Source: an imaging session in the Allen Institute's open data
# A repeated film shifts activity from one set of inhibitory neurons to another

A mouse watched the same 81-second film twenty times in a row. On average, the inhibitory neurons of its primary visual cortex hardly seemed to notice: their signal changed by about 3% from the first pass to the last four. That average hid two opposite movements. A set of cells near the surface, including two in five of those in layer 1, lost activity. A smaller set, lying deeper, steadily gained it. Half a minute after different footage came on, both changes were gone.

In this one session, then, repetition changed which inhibitory cells were working far more than it changed their total activity. The cells that would fade were also recognisable beforehand, because they already fluctuated together.

## The circuit and the experiment

Other work has divided cortical inhibitory neurons, or interneurons, into families with different targets. Parvalbumin cells inhibit the cell bodies of the excitatory pyramidal neurons. Somatostatin cells inhibit their dendrites, and many send axons up to layer 1, where feedback from other brain areas arrives. VIP cells, commonest in upper layer 2/3, mainly inhibit somatostatin cells. Layer 1 has interneurons of its own, many marked by the gene NDNF, which give slow inhibition to the tips of pyramidal dendrites. A shift of activity between families can therefore change which inputs a pyramidal cell listens to.

Here all the families carried the calcium indicator jGCaMP8s, with nothing to tell them apart. Every family name attached to these cells below is a guess. The Allen Institute imaged a column 400 µm wide at eight depths, from 40 to 310 µm, about 9.5 times a second. It held 589 usable cell bodies, after likely double sightings of one cell were removed. "Layer 1" below means the cells at 40 µm; those at 81 µm lie near its lower border.

The mouse, a male nearly five months old, had no task and was free to run on a disc, which it did 35% of the time. It saw 26 minutes of clips shown once each, then the 27-minute loop, then 24 more minutes of clips shown once each. "New" below means new within this session; whether it had seen any of the footage on earlier days is unknown. The logged film times were evidently two seconds early; allowing for that, the cells' response to a change of clip peaked at 0.16 seconds.

Most levels are given as a percentage of a cell's usual fluorescence during the once-only clips, allowing for focus drift and, except for brief episodes or where running is the subject, for running. This includes resting fluorescence, so it probably understates changes in firing.

## 1. Some cells fade with repetition while others grow

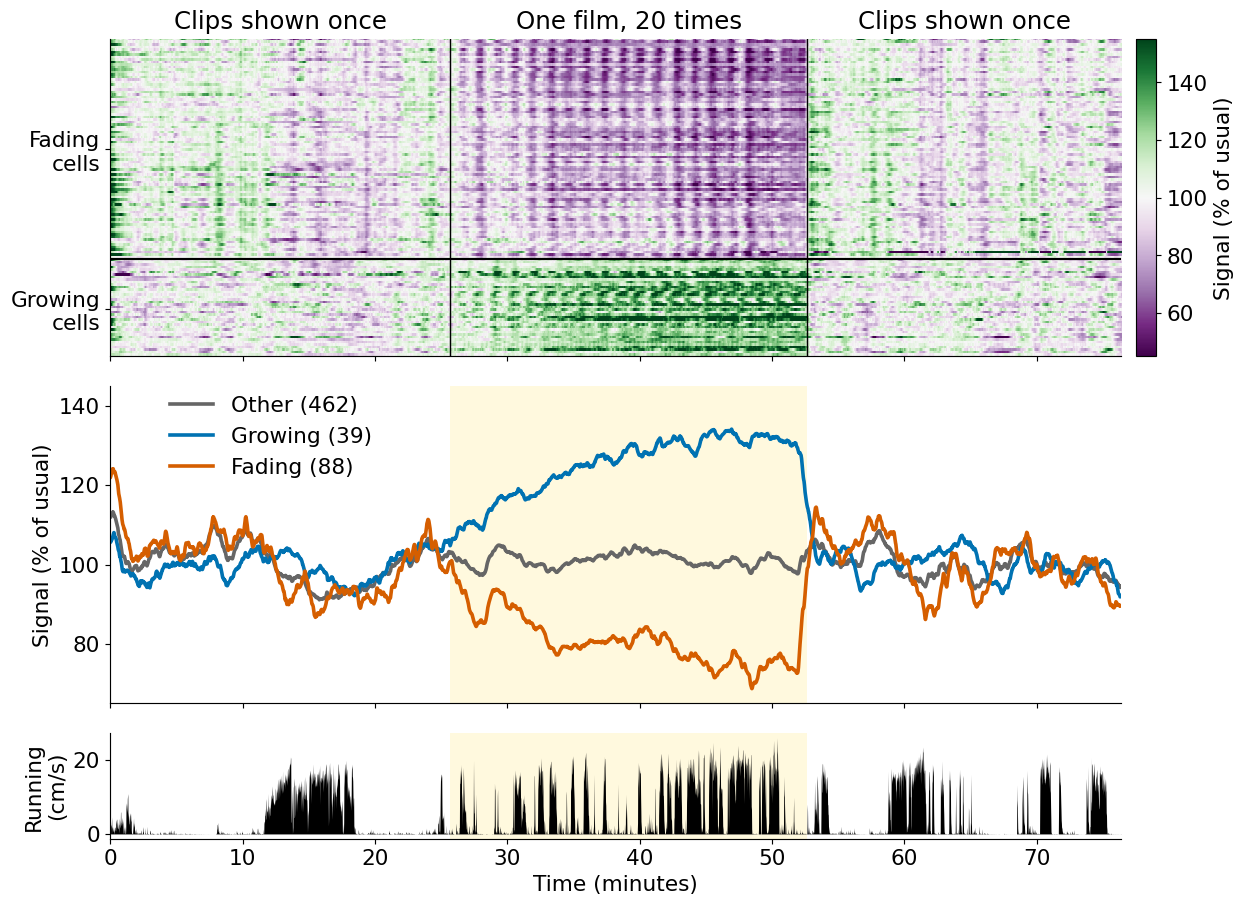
The figure shows the two sets of cells across the session, singly at the top and as 81-second averages in the middle. They are defined only by what they did when the loop ended, comparing its last four passes with an equal stretch of new clips. The 88 "fading" cells, 15% of the population, jumped up by more than 20% of their usual level. The 39 "growing" cells, 7%, dropped by more than 15%. The boundaries are cuts through a continuous range.

The earlier passes, which played no part in that choice, show how the cells got there. By passes 13 to 16, 87 of the 88 fading cells were below their first-pass level, and 38 of the 39 growing cells were above it. The mean change was 21% in each direction. Changes in the other 462 cells averaged out to less than 1%.

Over the whole loop, fading cells went from 96% of usual to 75%, and growing cells from 109% to 131%. Firing inferred from the calcium transients roughly halved in the first set and rose by about 85% in the second. The growth was fairly smooth, with a time constant of about 6.5 passes, or nine minutes (plausible range 5 to 10 passes). The fade was more ragged, and most of it had happened by the sixth pass.

The cells largely kept their preferences. Between the first three and last six passes, fading cells lost 20% at their least favoured moments of the film and 17% at their most favoured. Growing cells gained 16% and 19%. In most cells the whole response was turned down or up.

Any given moment of the film came round only once in 81 seconds, so brief adaptation to a particular image is an unlikely cause. Synapses, here or upstream, may have stored something of the film. But a change spread across the whole film would equally fit a slowly building state, such as waning attention.

## 2. What took minutes to build is gone within half a minute

Between 10 and 30 seconds after the loop ended, with the mouse not running, the growing cells were back at 99% of usual. Their fall took about 12 seconds. In the same stretch of the previous five passes they had been at 129 to 137%. The fading cells were at 114%, against 72 to 107%, with the higher of those values coming from passes in which the mouse ran. They averaged 109% over the first five minutes or so and then settled near their usual level.

The rebound of the fading cells cannot be timed to the new footage. They had already leapt from about 70% to 130% in the last seconds of the loop, as the mouse took a few steps. What set this occasion apart was that they stayed high after it stopped.

An ordinary change from one new clip to the next did nothing comparable. It raised the fading cells by under 2%, the same as other cells.

The fading cells were therefore not exhausted, and the growing cells had not become more excitable to everything. The change was tied to the repeated film, or to the state that the film induced. The loop never returned, so the session cannot say whether a memory of it survived the switch.

## 3. Fading belongs to the surface

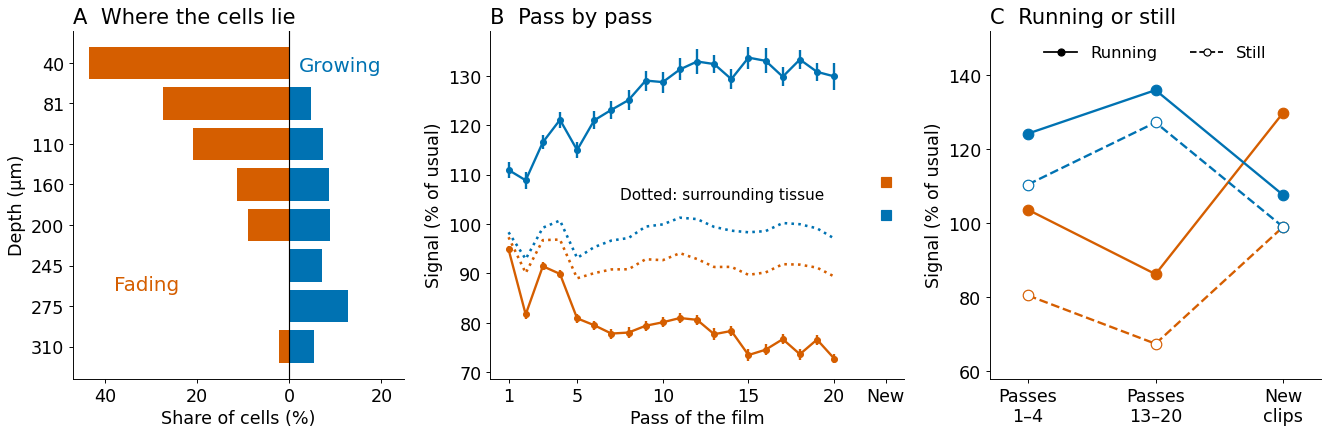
Fading cells made up 43% of the cells at 40 µm, in layer 1 (panel A). Their share fell to 27% at 81 µm, 21% at 110 µm and about 10% at 160 to 200 µm. Of 222 cells at 245 µm or deeper, only two faded. Growing cells were absent from the 76 cells at 40 µm and made up 5 to 13% at every other depth.

Several duller explanations fail. The tissue around the fading cells dimmed too, by about 7%, while that around the growing cells barely changed (panel B, dotted lines). It lost only about an eighth as much light as the fading cells did, so they did not inherit the effect from background glow. The mouse ran more as the loop went on, 60% of the time in the last eight passes against 26% in the first four. But running excited the fading cells, and both trends held when the same film moments were compared in stillness only or running only (panel C).

Focus drift is a more serious rival. The tissue moved about 7 µm during the session, and this was the largest cause of slow brightness change in single cells. It did not reverse at the end of the loop, however. With no allowance for drift, cells chosen in the same way had changed by a median of −20% and +21%, against −7% for the rest, though the mean fade was only 13%. With no selection either, the whole layer 1 population went from 100% to 83% and back to 102%.

Arousal is only partly excluded, because no pupil measurement was available. Allowing for the activity of strongly running-linked interneurons, as a stand-in for arousal, left both trends intact. Yet the fading cells could also sink without repetition. In the still last minute of the session they averaged 76% under new footage, against about 67% in stillness late in the loop. The growing cells had no such episode: after the session's opening, no minute of once-only clips lifted them much above 110%. A loss of interest could therefore be the mechanism of the fade, while the growth looks more specific to the loop.

The depths suggest identities. In other work, layer 1 NDNF cells in auditory cortex responded less after sounds were repeated without predicting anything (Abs et al., 2018). VIP cells in visual cortex were driven by novel images and suppressed by familiar ones (Garrett et al., 2020). Somatostatin cells in layer 4 became more active as a grating grew familiar over days (Hayden et al., 2021). My guess is that the fading cells are NDNF and VIP cells, and that many growing cells are somatostatin cells. If so, much of an exchange usually studied across days can appear within ten minutes.

One result has no counterpart here. Hayden and colleagues found that layer 4 parvalbumin cells disengage with familiarity. The deeper planes here should contain many parvalbumin cells, yet almost nothing in them faded. Those planes lie mostly above layer 4, however, and that part of the change may also need more time or a different stimulus.

## 4. Layer 1 holds distinct groups, and only one rebounds

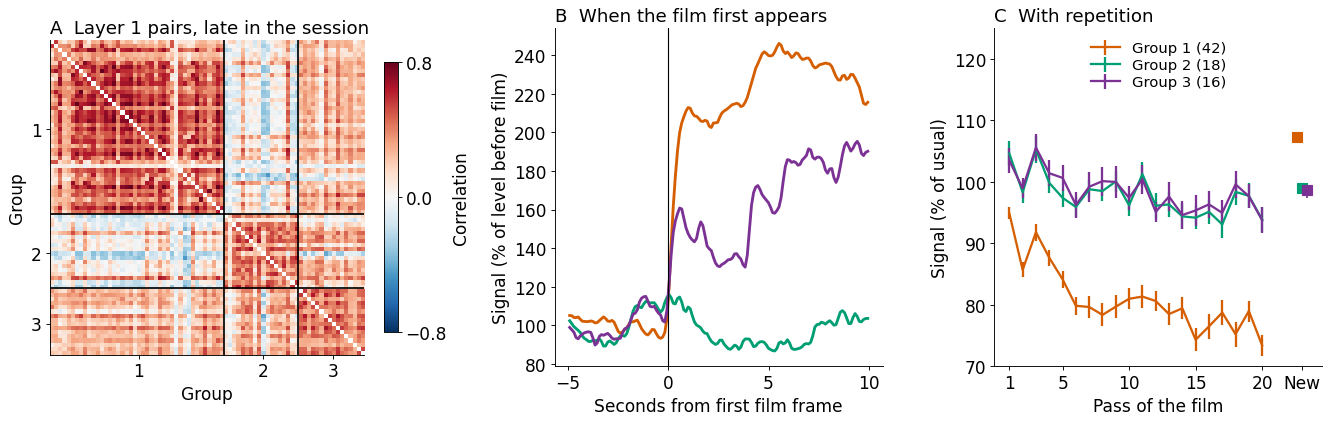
The layer 1 cells can be sorted into three groups, of 42, 18 and 16, by how their activity rose and fell together before the loop began. The groups were still there half an hour and more later, under different footage (panel A). Cells within a group correlated at about 0.4. Groups 1 and 3 were partly related, at about 0.2, while groups 1 and 2 were unrelated, at 0.03. The groups were intermingled, and members more than 250 µm apart still correlated at about 0.4.

They met the start of the session differently (panel B shows group means). When the first clip appeared, the median group 1 cell brightened by 88% and the median group 3 cell by 43%. Group 2 did not rise at all (−5%), although its cells later followed the repeated film about as reliably as the others.

Group 1 contained 32 of the 33 fading cells in layer 1. It went from 95% of usual to 77% during the loop and rebounded to 107% (panel C). The other two groups slipped by 7 to 9 points and regained only 2 or 3. Three is a convenient number and not a proven one, but divisions into two, four or five groups also set the fading cells apart.

The same rule held through the column. A cell's jump at the end of the loop could be predicted from the jumps of the five cells it had most resembled before the loop, with a correlation of 0.79 after allowing for depth. Shuffled cells rarely exceeded 0.09.

Sensitivity to repetition thus seems to be a standing property of particular cells, probably set by their type and by the input they share. That would fit the finding that fine molecular subtypes of interneuron differ systematically in how they follow brain state (Bugeon et al., 2022).

## 5. Fading and growing cells do not share their fluctuations

Interneurons here tended to rise and fall together. Departures from the average film response, beyond those explained by running, correlated at 0.13 in the average pair. Among fading cells the figure was 0.33. Between a fading and a growing cell it was −0.03, where random pairs from the same depths gave 0.14. None of 500 random assignments came close.

There was also a hint of a trade at particular scenes. The moments at which growing cells gained most tended to be those at which fading cells lost most (correlation −0.37 using separate passes), though this varied greatly with the passes compared.

A known connection could produce this. Somatostatin cells strongly inhibit layer 1 NDNF cells, and Abs and colleagues proposed that growth in the first contributes to habituation in the second. The evidence here falls well short of showing it. The pairs were nearly uncorrelated, not strongly opposed, and a common input with opposite effects would look the same. The growing cells were also a loose collection, correlating at only 0.10 with one another. Fifteen of them, mostly deep, were unmoved or somewhat suppressed by running, while the other 24 typically rose 17% with it. They may be more than one type.

## 6. Every cell follows the film, but running weighs most near the top of layer 2/3

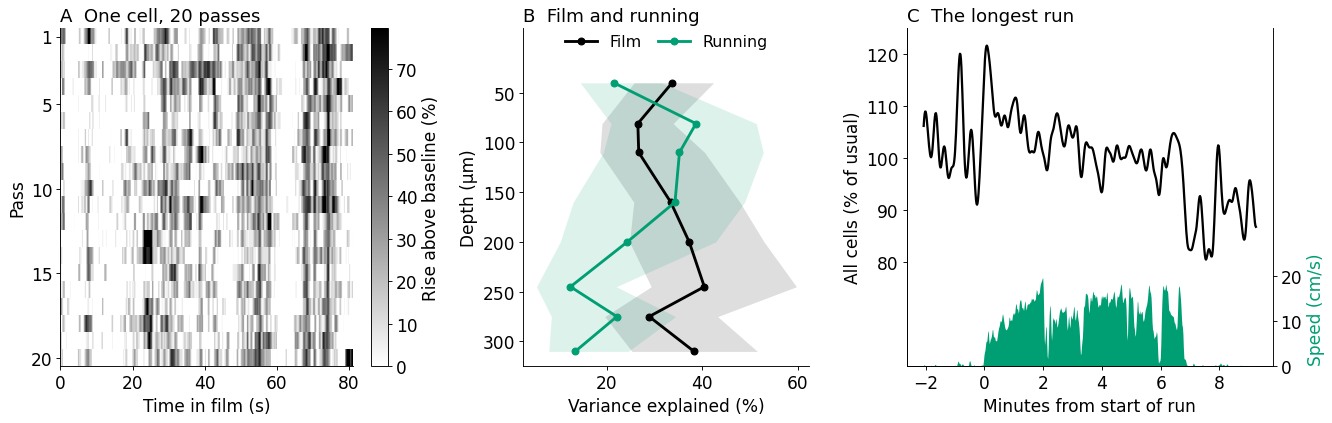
All 589 cells followed the film more consistently than time-shuffled passes allow. The median correlation between two single passes was 0.50, as in the cell in panel A, and 0.45 after discounting everything shared with the surrounding tissue. Half a second of population activity identified the moment in the film, to within about half a second, 93% of the time on held-out passes. Chance was 2%. Fifty cells from any one depth managed 57 to 68%, so layer 1 was about as informative as the layers beneath it.

Running raised activity in 75% of cells and lowered it in 2%, with a median change of +15%. Such broad excitation during visual stimulation is known for all three main families (Pakan et al., 2016). Its weight depended strongly on depth (panel B, medians and middle halves). Running alone accounted for 39% of the median cell's variance at 81 µm, against 26% for the film. At 310 µm the figures were 13% and 38%. At 40 µm running fell back to 21%.

The broad peak, from 81 to 160 µm, lies where VIP cells are common, and probably reflects their known sensitivity to the acetylcholine released during locomotion. It lies below the peak of fading, but the two influences overlap. Running raised the median fading cell by about 21%, against 15% for unclassified cells.

The film also appeared to shape the behaviour. The mouse ran 61% of the time between seconds 45 and 65, against 30% in the first 38 seconds (p = 0.008 for locking to the film). Some of what a simple average would call a visual response was therefore a response to running.

## 7. The effect of running partly wears off while the mouse keeps running

Across 16 runs longer than half a minute, the population stood 17 points above its pre-run level in the first seconds, and only 10 points above after 20 to 30 seconds. Speed held up, at about 14 cm/s. The decline appeared in 12 of the 16 runs. More than half the runs fell within the loop, and discounting the scenes they coincided with leaves a decline of about 4 points.

One run lasted nearly seven minutes, with brief pauses (panel C). The population began it at 113% of usual, with the mouse at 7 cm/s, and ended it at 100%, with the mouse at 12 cm/s. After the stop, activity averaged 89% for two minutes, against 103% just before the run. This is a single episode under changing footage, but it agrees with the shorter runs.

Part of the response probably reflects the surge of arousal that accompanies a start, and not speed itself. Consistent with that, the cells' rise began a second or so before the run, although small movements of the disc began then too.

## 8. Without a film, most of the population goes quieter

The recording includes only about seven seconds without a film at each end, when the screen was presumably blank, so this finding is a glimpse. When the first clip appeared, 89% of cells brightened. The median rise was 96% in the cells that would later fade, 43% in the unclassified cells and 22% in those that would grow. Much of the surge had gone within three minutes. When the last clip ended, 82% of cells dimmed, although equally widespread dips occurred at about one moment in fifteen during the clips. Only 31 cells, about 5%, were more active without a film at both ends.

The cells that lost most without a film also tended to lose most during the five quietest seconds of the loop (rank correlation about 0.45 at either end). Those lulls may be moments when visual drive nearly lapses. The growing cells did not simply favour weak input, since they too were typically dimmer without a film.

## What this suggests about the circuit

The session shows a reliable response of inhibitory cells to a film, with two slow influences laid over it. Running lifts most cells, above all near the top of layer 2/3, and its effect partly decays. Repetition, or the state it brings on, acts strongly on about a fifth of the cells, lowering a tightly coordinated superficial set and raising a looser, deeper one.

If the guessed identities are right, control of the pyramidal dendrites shifts from layer 1 cells towards somatostatin cells as a scene becomes familiar, and shifts back soon after something new appears. That could help decide when feedback reaches those dendrites. No pyramidal cells were recorded, and the evidence is one mouse, one repeated film and one switch. The most direct test would be to identify these same cells by their genes, and to show the loop again after the break.

